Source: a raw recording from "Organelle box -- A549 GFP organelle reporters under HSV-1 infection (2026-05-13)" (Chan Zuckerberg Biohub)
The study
The archive films live A549 human lung adenocarcinoma cells, each well carrying one of eight GFP-tagged organelle markers, either uninfected or given mCherry-tagged herpes simplex virus 1 (HSV-1) at MOI 3.

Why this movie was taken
It is one field of many in a systematic collection pairing organelle reporters with infection; it was not chosen for what it shows. Virus was added at 0 h. Top left: GFP-tagged COG8, a Golgi apparatus marker, as the archive's maximum projection, which may not span the whole cell depth. Top right: label-free phase reconstructed from brightfield, one plane. Bottom left: the virus's mCherry, which fills infected cells, one plane. Bottom right: Hoechst (DNA), one plane. Spinning-disk confocal; 8 frames at 0, 3, 6, 9, 12, 15, 18 and 21 h; 0.352 µm per pixel. Fluorescence has fixed contrast and gamma 0.7; the brightest parts can saturate. Bleaching, drift and focus are uncorrected. Cells can move, divide or detach unseen between frames. Uninfected controls with the same marker are in well D3; fields of one well may overlap and are not independent replicates.

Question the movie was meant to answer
No specific question is stated. A neutral one: over 21 h after virus addition, do the COG8-GFP pattern, cell shape, mCherry signal and Hoechst-stained nuclei change, and if so when and in which cells?

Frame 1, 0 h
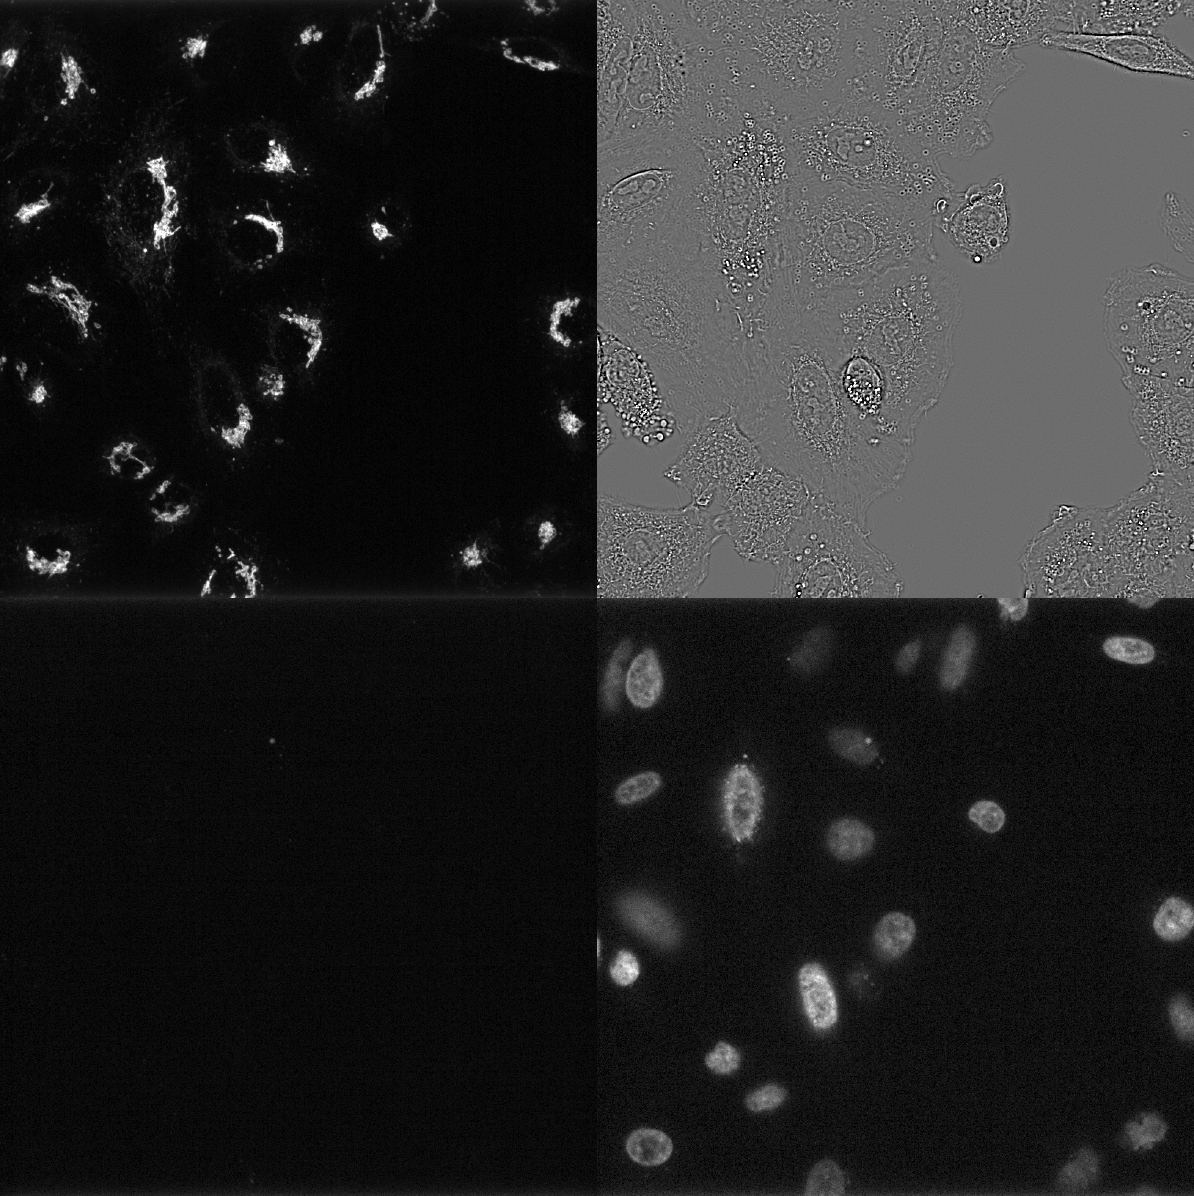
These A549 lung epithelial cells are at the starting line: HSV-1 has just been added, and no cell yet shows viral expression. The mCherry panel is dark except for a speck far smaller than a cell, probably debris or an aggregate. COG8 belongs to the COG complex, which tethers vesicles recycling enzymes between Golgi cisternae, so COG8-GFP marks the Golgi's membranes. In most cells it forms a compact ribbon or crescent capping one side of the nucleus, as expected when microtubules gather Golgi stacks near the centrosome. Two neighbouring cells with small nuclei instead have Golgi pieces scattered around them; they may be recent daughters still rebuilding the ribbon.

Most cells are flat, with thin lamellae spreading into open space, but one at the patch edge is already compact and blebbed, so rounding later need not mean infection. Nuclei are mostly oval with textured chromatin; their differing brightness partly reflects the single focal plane.

From other work, HSV-1 delivers its DNA to the nucleus, replicates there, and takes its final envelope from trans-Golgi or endosomal membranes, often dispersing the Golgi. The experiment can test whether ribbons break up, and whether that follows mCherry onset in the same cells.

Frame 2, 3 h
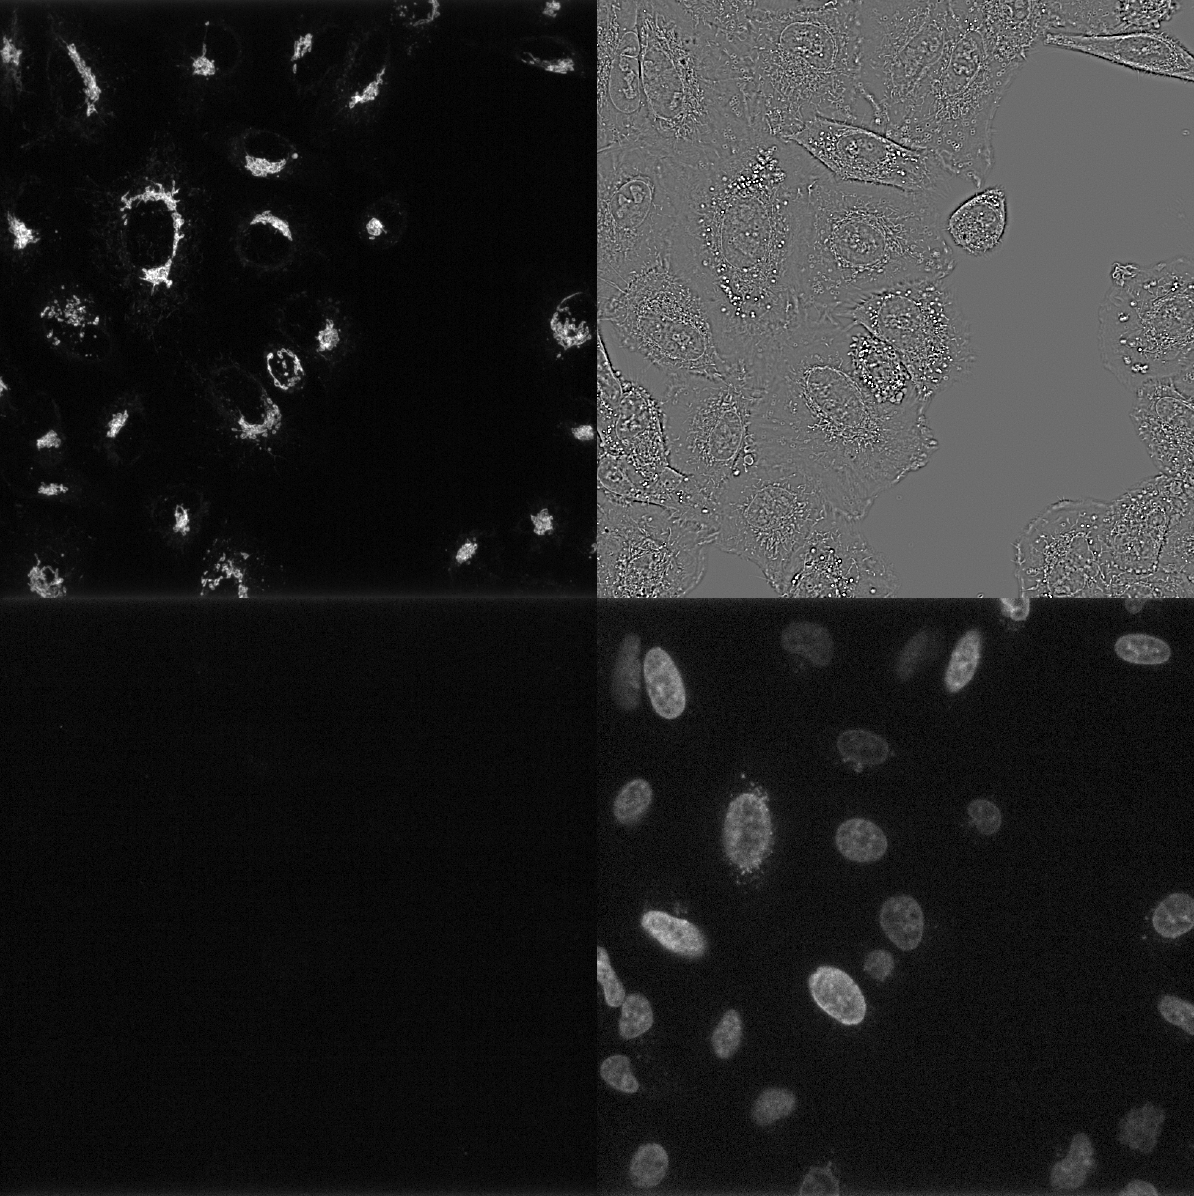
By 3 h no cell has detectable viral mCherry, so infection is either still too early to report or absent. From other work, incoming HSV-1 can already be expressing its first genes by now, but fluorescent protein needs time to accumulate and mature.

The Golgi is nevertheless being remodelled, in different directions. The two neighbours with scattered COG8 fragments have each gathered them into one compact cluster as their nuclei moved apart, supporting the idea that they were daughters finishing ribbon reassembly. One cell near the left edge instead turned a connected ribbon into scattered pieces, while the large granular cell's ribbon now wraps most of its nucleus. Without mCherry, these could be normal cycling or migration, or an early viral effect.

The blebbed edge cell has become smooth and kept its compact Golgi, so its blebbing was reversible rather than terminal. Its flat neighbour has narrowed to a spindle. Nuclei remain intact; many look sharper or broader, partly through focus.

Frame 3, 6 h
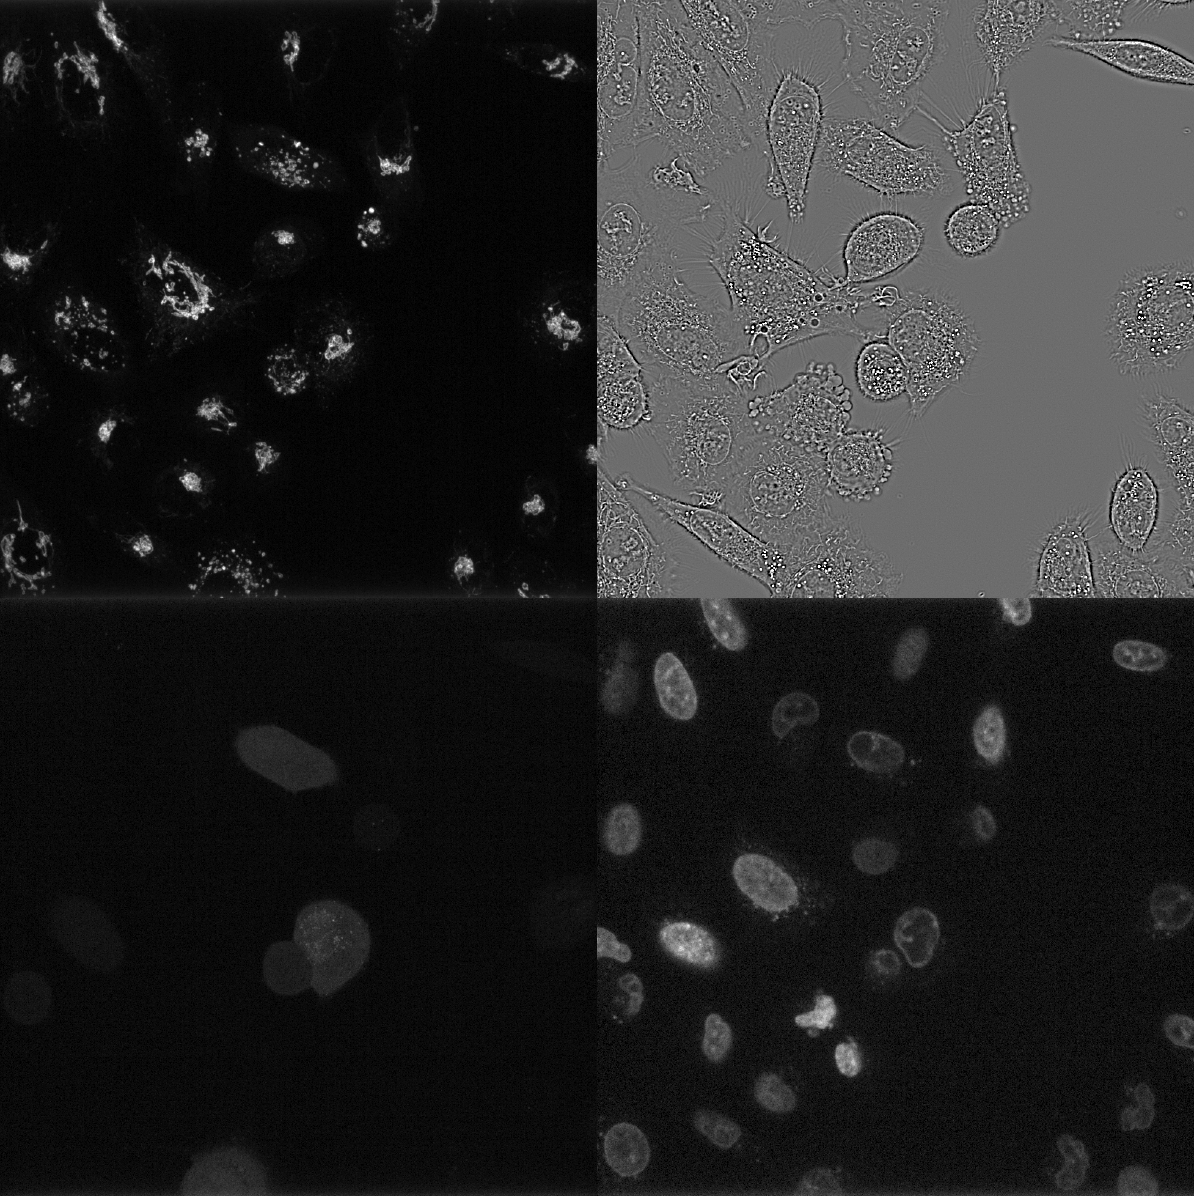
Infection becomes visible now, and host nuclei are being reorganised with it. mCherry fills a subset of cells: an elongated cell, a touching pair, one at the bottom edge, and faintly several others. In the elongated cell and the pair, Hoechst has withdrawn to the nuclear rim, leaving a dim interior. This is probably chromatin pushed outward by growing viral replication compartments, as known for HSV-1. A crescent-shaped nucleus near the top shows the same hollowing without visible mCherry, so the reporter may lag.

The elongated cell's COG8 ribbon has broken into puncta, yet the larger cell of the pair keeps a cluster. The left cell scattered at 3 h now glows faintly, and the bottom cell, also fragmented then, glows more strongly. Golgi dispersal can therefore precede detectable mCherry, favouring an early viral effect.

Many cells have retracted, including mCherry-dark ones. Two blebbing, mCherry-dark cells with bright, compact nuclei replace one large flat cell, probably daughters of an unseen division, though apoptosis is possible.

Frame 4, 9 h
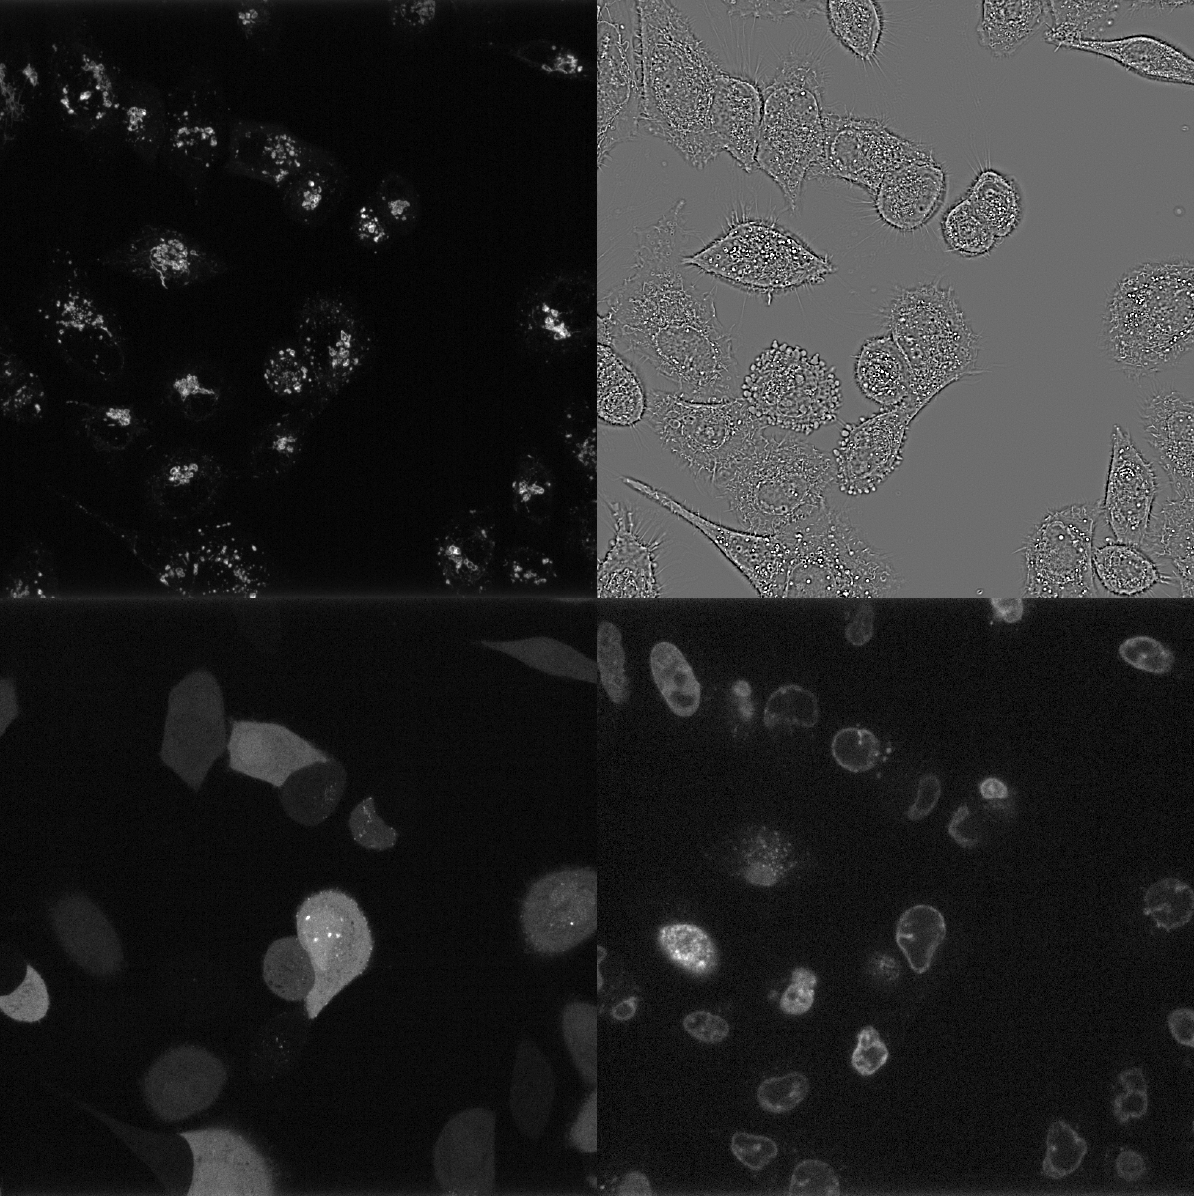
Infection becomes widespread over this interval: roughly half the cells or more (about 15 of 24 nuclei in focus) now express mCherry, and those lit at 6 h have brightened strongly, so the staggered onset probably reflects differing viral dose or cell state. The hollow, crescent nucleus near the top, mCherry-dark at 6 h, now sits in a positive cell, supporting the idea that chromatin reorganisation can precede the reporter. Several newly positive cells also have rim-like Hoechst. The large flat nucleus at upper left has opened dark, chromatin-poor patches without mCherry, possibly early replication compartments.

Viral protein is also concentrating inside nuclei. In the pair's larger cell, the fine mCherry specks lying over the nucleus at 6 h have given way to a few bright foci, and the right-edge cell's nucleus is speckled too.

The Golgi response is less uniform. COG8 has loosened into pieces in the top cell and the pair's larger cell, yet a positive cell below the blebbing ones keeps a compact cluster. The left cell, still full of chromatin, has gathered its fragments to one side, so dispersal can partly reverse.

Two mCherry-dark cells have contracted sharply, including the large granular one. Of the two blebbing cells, one is lengthening, with mCherry specks and a faint glow; the other stays rounded with a two-lobed nucleus. Both keep clustered COG8, consistent with sister cells slow to respread.

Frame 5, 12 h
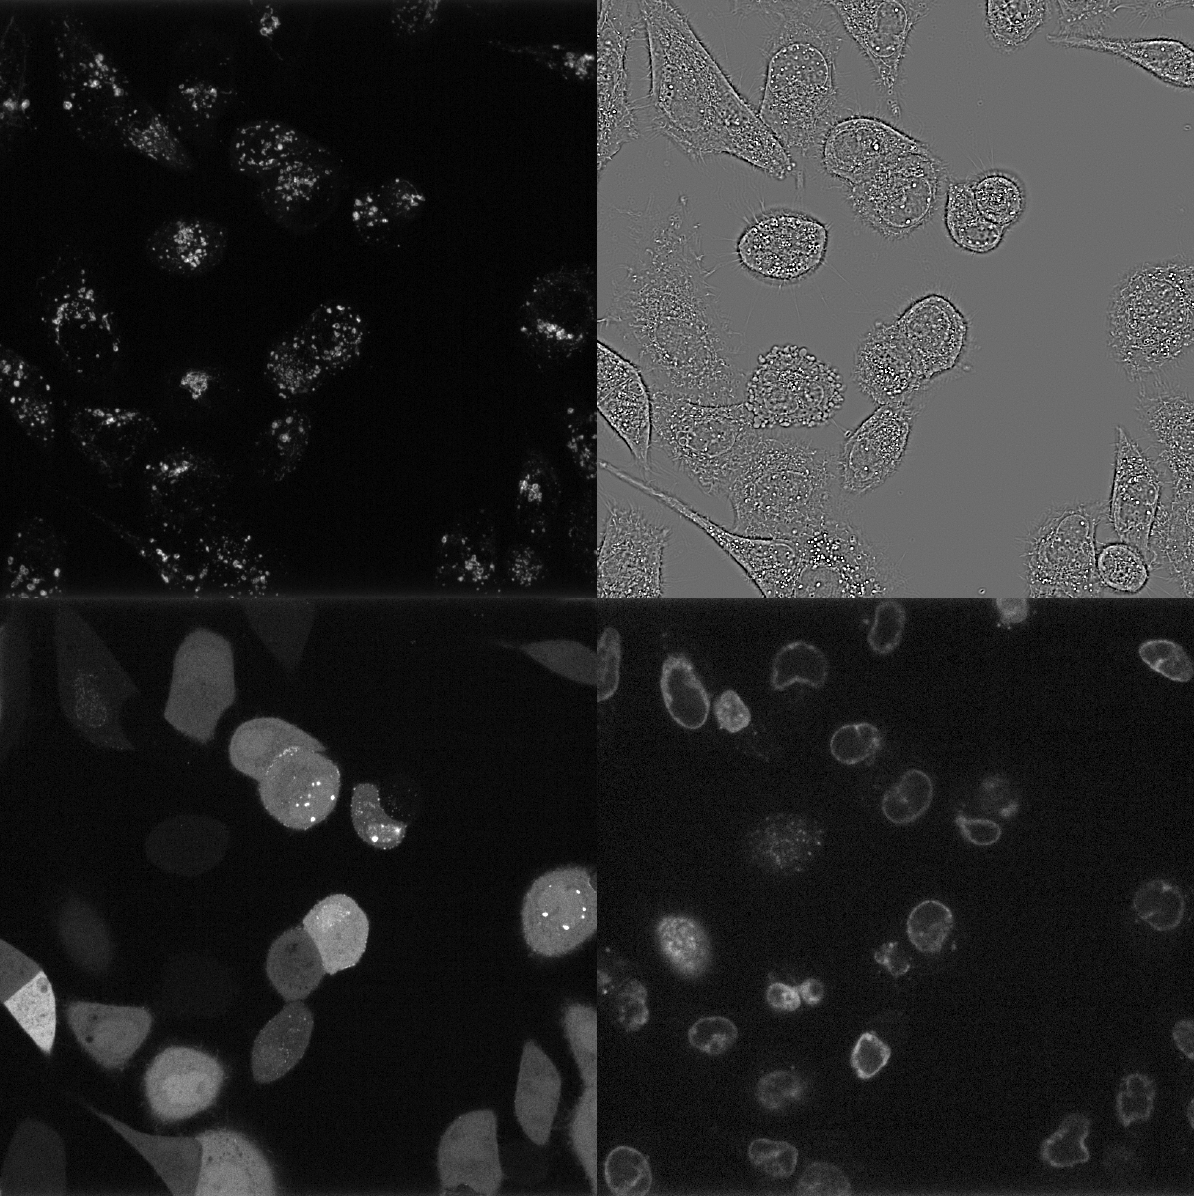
Infection now reaches nearly every cell in the field, and Golgi dispersal catches up with it. COG8 clusters in the pair's larger cell and in the positive cell below the blebbing ones have broken into scattered puncta. The granular cell shows the same change while its mCherry is barely detectable, and so does a flat, mCherry-dark neighbour of the upper-left cell. From other work, Golgi fragmentation accompanies the accumulation of capsids in the cytoplasm late in the cycle (PMC7948757), so in these dim cells the reporter probably lags. The upper-left flat nucleus has gone from dark patches to a hollow rim, and its cell is now faintly positive, supporting viral replication compartments. The left cell remains chromatin-filled with no mCherry gain, so its infection is slow or stalled.

Nuclear mCherry foci come and go. The pair's larger cell has lost the distinct foci it had at 9 h as it contracted, while the round cell against the elongated one has brightened strongly and gained several. Small puncta also line cell edges and one contact, where HSV-1 particles are known to accumulate (PMC10883806), but the tagged protein here is unspecified.

The two blebbing cells diverge. One has smoothed, brightened and developed a rim-like nucleus. The other stays blebbed and barely positive, its nucleus now two joined compact bodies. Its COG8 remains clustered, so a misshapen nucleus after division is at least as likely as apoptosis.

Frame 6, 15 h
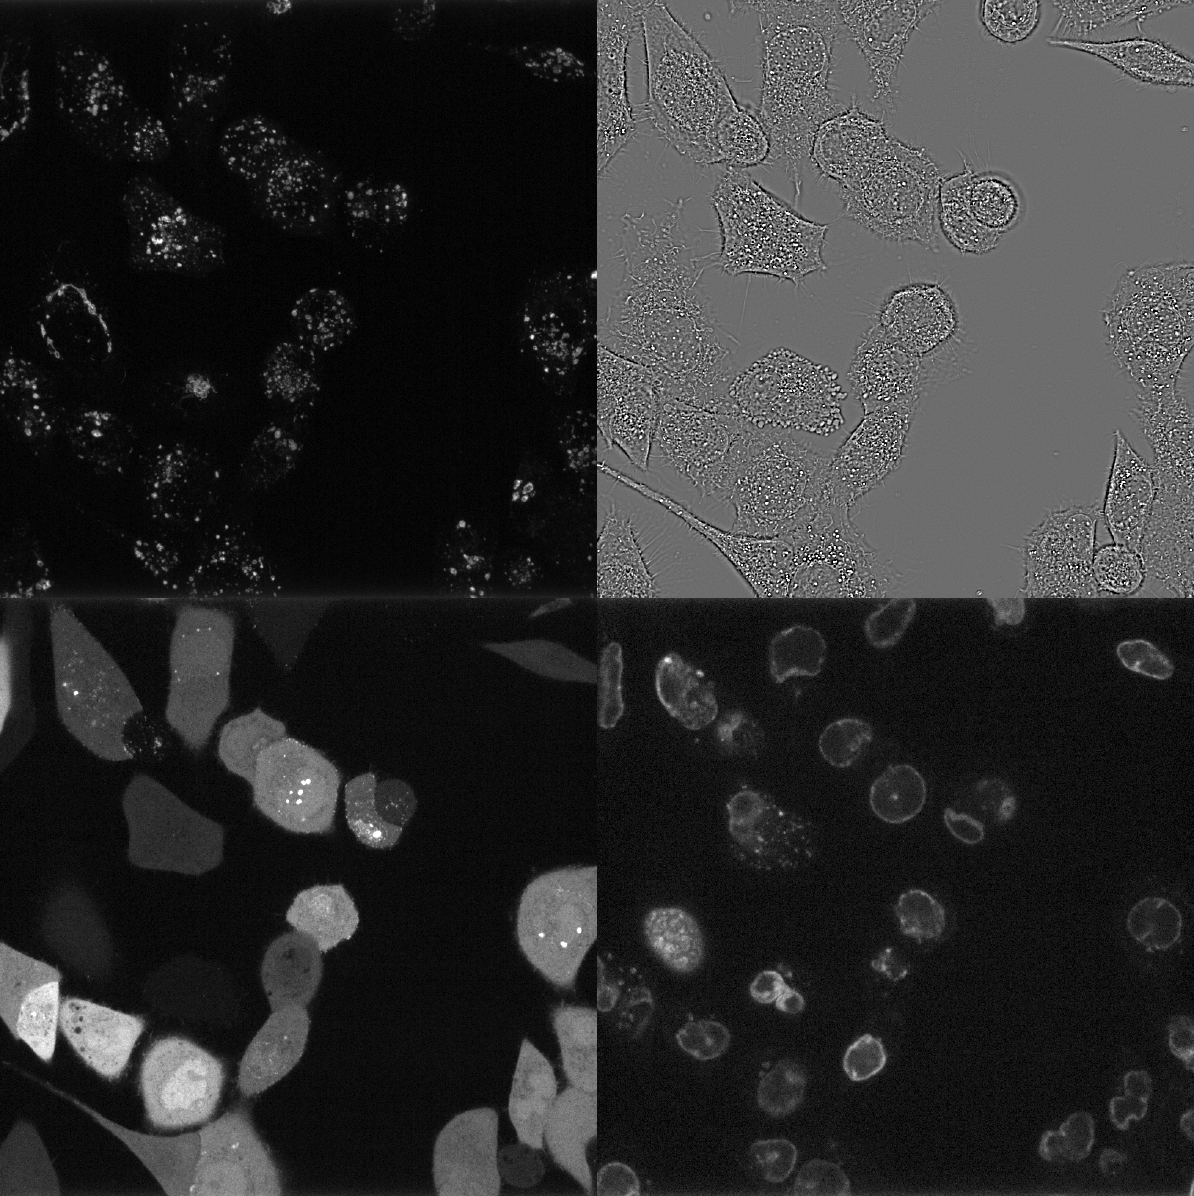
Infected cells move deeper into the viral programme while the left cell diverges further. Its nucleus stays full of chromatin, its mCherry has not risen since 9 h, and its COG8 pieces have joined into a thin ribbon arching around most of the nucleus. Its Golgi has therefore largely reconnected, strengthening the case for stalled or restricted infection. Elsewhere, COG8 is more finely scattered in the touching pair, and the large right-edge cell has lost its compact cluster.

Two lower-left cells brighten strongly, one concentrating mCherry over its nucleus. The upper-left cell also brightens and gains mCherry foci as its Hoechst rim becomes patchy. Its flat neighbour, whose Golgi had already dispersed, has rounded up against it and now carries bright mCherry specks with little or no diffuse signal. The specks could be virus-derived material acquired from a neighbour or the first products of its own infection. At the patch edge, the cell that was blebbed at 0 h is now a bright crescent cupping a round partner. That partner, specked at 12 h, is now diffusely positive, compatible with local spread or late primary infection.

The contracted granular cell has respread despite infection. The blebbed cell has flattened, and its nuclear bodies now look hollow and lobed, so it is alive and its nucleus is being reorganised too.

